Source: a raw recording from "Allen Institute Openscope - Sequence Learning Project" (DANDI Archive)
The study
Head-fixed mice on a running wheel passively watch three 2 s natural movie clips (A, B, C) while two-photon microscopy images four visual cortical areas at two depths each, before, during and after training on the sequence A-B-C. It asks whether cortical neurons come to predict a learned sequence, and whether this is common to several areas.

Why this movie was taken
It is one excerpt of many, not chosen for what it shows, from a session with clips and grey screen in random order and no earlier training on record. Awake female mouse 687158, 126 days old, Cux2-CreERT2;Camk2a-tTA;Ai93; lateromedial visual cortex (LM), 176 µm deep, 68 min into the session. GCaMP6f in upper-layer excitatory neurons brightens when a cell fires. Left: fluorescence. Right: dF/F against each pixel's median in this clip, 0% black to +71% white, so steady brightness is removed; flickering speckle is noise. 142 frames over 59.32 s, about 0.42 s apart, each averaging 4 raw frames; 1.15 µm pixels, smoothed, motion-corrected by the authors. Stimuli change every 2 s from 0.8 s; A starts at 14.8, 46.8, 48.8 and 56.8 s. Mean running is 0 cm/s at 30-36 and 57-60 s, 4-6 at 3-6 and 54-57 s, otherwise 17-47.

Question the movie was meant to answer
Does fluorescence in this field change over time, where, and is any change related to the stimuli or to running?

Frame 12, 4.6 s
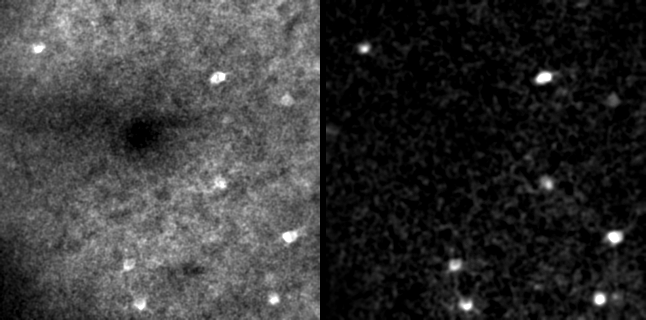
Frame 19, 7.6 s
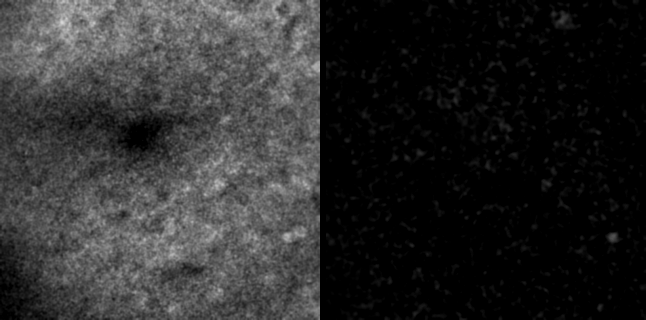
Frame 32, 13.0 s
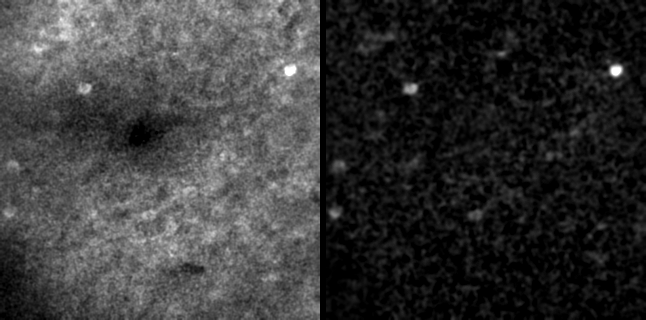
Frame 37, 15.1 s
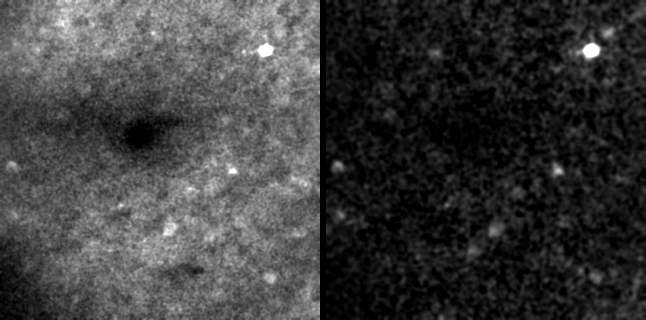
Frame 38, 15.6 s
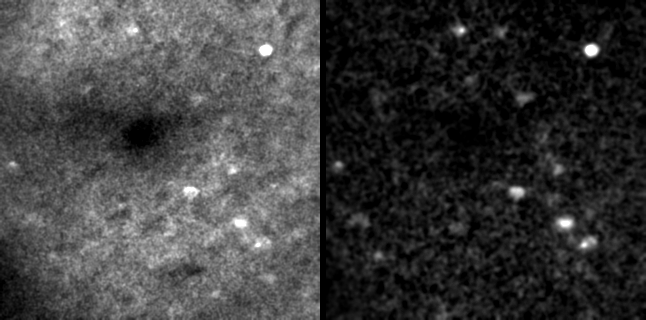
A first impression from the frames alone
One LM neuron marks a late moment of clip C in all nine complete showings, running or still. The cell brightens 1.3-1.8 s into every complete C (about 2.1, 14.3, 18.1, 24.4, 32.4, 42.1, 46.3, 52.2 and 54.3 s), usually past the dF/F ceiling, and at that delay in no A, B or grey. It still fires when C directly follows C (52.2 then 54.3 s), so it shows no obvious adaptation. It also fires with the mouse still (32.4 s, weaker), when other C cells drop out. Reliability in a single upper-layer cell is expected for natural clips. Less expected is that it survives a state change that alters its neighbours. Inference: strong feedforward drive by one brief feature, or slow integration over the clip.

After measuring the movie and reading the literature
Clip-timed neuron never misses, then misses half
A single cell in a mouse's visual cortex lit up at the same late moment of one film clip in all nine showings, and a week later what looks like the same cell kept that moment but answered in only 7 of 13 showings, for a reason these recordings cannot settle.

First, what could not be tested: the rest of each session, the clip frames, altered clips, and rest against running at one depth on one day. The cause of any change in this cell's reliability therefore stays open.

The cell is real and does what the first reader said. A round soma near the left edge brightens 1.3-1.8 s into nine of nine complete showings of clip C, and in none of 20 showings of A, B or grey. It is the most repeatable of 100 active spots (trial correlation 0.95, median 0.18). Motion, duplicated frames and edge effects do not explain it. The even peaks are partly the display ceiling: on pixels that never clip, responses vary 2.8-fold, but none is missing. A weak early response in three showings means it is not confined to one moment.

That it survives rest hangs on one showing, which was the smallest in area and the shortest. One running showing had nearly as low a peak, and response does not follow speed significantly. The neighbours' loss is also softer than stated: four of six other C cells drop out.

A recording of the same field a week later, after three training sessions and with the mouse still, gives a further test. It aligns through the mean image (r = 0.79), the patch around the cell fits without further shift, and an active spot lies within 2 pixels of the predicted place. It fires late in C at the same delay and in none of 16 other showings, but in only 7 of 13 C: two strongly, five faintly, six not at all. Many misses were what the first reader said would refute the claim, though here they come from another session.

So timing repeats and unfailing firing does not. Running or arousal, drift or training over the week, and a focus difference are all live. The focus rival is not idle: the second recording creeps toward the first plane with time, and its two strong responses come late, although hits and misses do not differ in plane similarity. Feedforward drive by a brief feature and slow integration cannot be told apart.

The nearest paper opened, PMC8397750, reports V1 episodes stable in time and unstable in gain over weeks. PMC8397766, PMC10619982 and PMC8967903 cover drift, tuning at rest, and higher reliability while running. What is left is one clean LM example of a known kind. No paper from this dataset was found.

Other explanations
1. Drift, or three training sessions, over the week: 30%. For: such drift is published. Not separable here from running.
2. Focus: nominal depth 176 then 169 µm, baseline soma less visible: 25% as main cause. For: in the second movie similarity to the first movie's plane rises with time (rho 0.41, p < 0.001), the two strong responses come late, and baseline is slightly higher in hit trials (2246 against 2139, p 0.07). Against: plane similarity does not differ between hits and misses (p 0.23), lateral shift is at most 0.40 px, and hits fall in both halves (3 of 7, 4 of 6).
3. Different cell in the second movie: 5%.
4. Slow integration over the clip: 10%. dF/F is near flat until about 1.05 s in most trials, then rises in one or two frames; not excluded without cut or reversed clips.
5. Learned sequence signal: below 5%. Random order, no earlier training, response after A, B, C or grey.
6. Motion, edge or splice artefact: below 1% for the main movie.

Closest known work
Nearest: PMC8397750 (Xia 2021, opened in passages): V1 L2/3 cells answer repeated natural movies in sparse episodes precise in time across weeks but unstable in gain. Same: fixed moment, changed gain a week later. Differs: V1, GCaMP6s; it leaves open whether behaviour explains the gain changes.
PMC8397766 (Marks and Goard 2021, opened in passages): natural-movie responses drift across sessions with gain and loss of peaks in V1; arousal judged not to explain it.
PMC8967903 (Christensen and Pillow 2022, opened in passages): Allen data including LM; single-neuron reliability higher while running, computed on gratings.
PMC10619982 (Purandare and Mehta 2023, opened in passages): movie-fields in most visual neurons, tuning intact at rest; LM not named in the passages read.
PMC9481246 (Sadeh and Clopath 2022, opened in passages): behavioural-state change lowers similarity of natural-movie responses and can pass for drift.
Left as new: only one LM example, with single showings that fail outright at unchanged timing.

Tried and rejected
Saturation as the cause of reliability: rejected, all 9 trials remain on unsaturated pixels, but it explains much of the even peak height. Image motion: rejected. Preceding stimulus as cause of the misses: no pattern for B, C or grey; both C after A miss, too few to judge. Field-wide activity as cause of the misses: no correlation. Depth change: tested by plane similarity, not excluded. Field-wide fall in reliability: 20 of 22 spots reliable in the main movie are less so at the mapped place a week later, but only 36% of all main-movie spots have an active partner within 4 px (10% by chance) and they were selected for reliability, so this count is not used as proof.
Averaging and excerpting: 4-frame averaging (0.42 s) blurs latency to about ±0.2 s and the excerpts cover 1 min of each session, so the contrast of 9/9 with 7/13 may partly reflect which minute was cut; neither can create C-only timing in two movies. Cropping, smoothing and median subtraction do not act by stimulus.

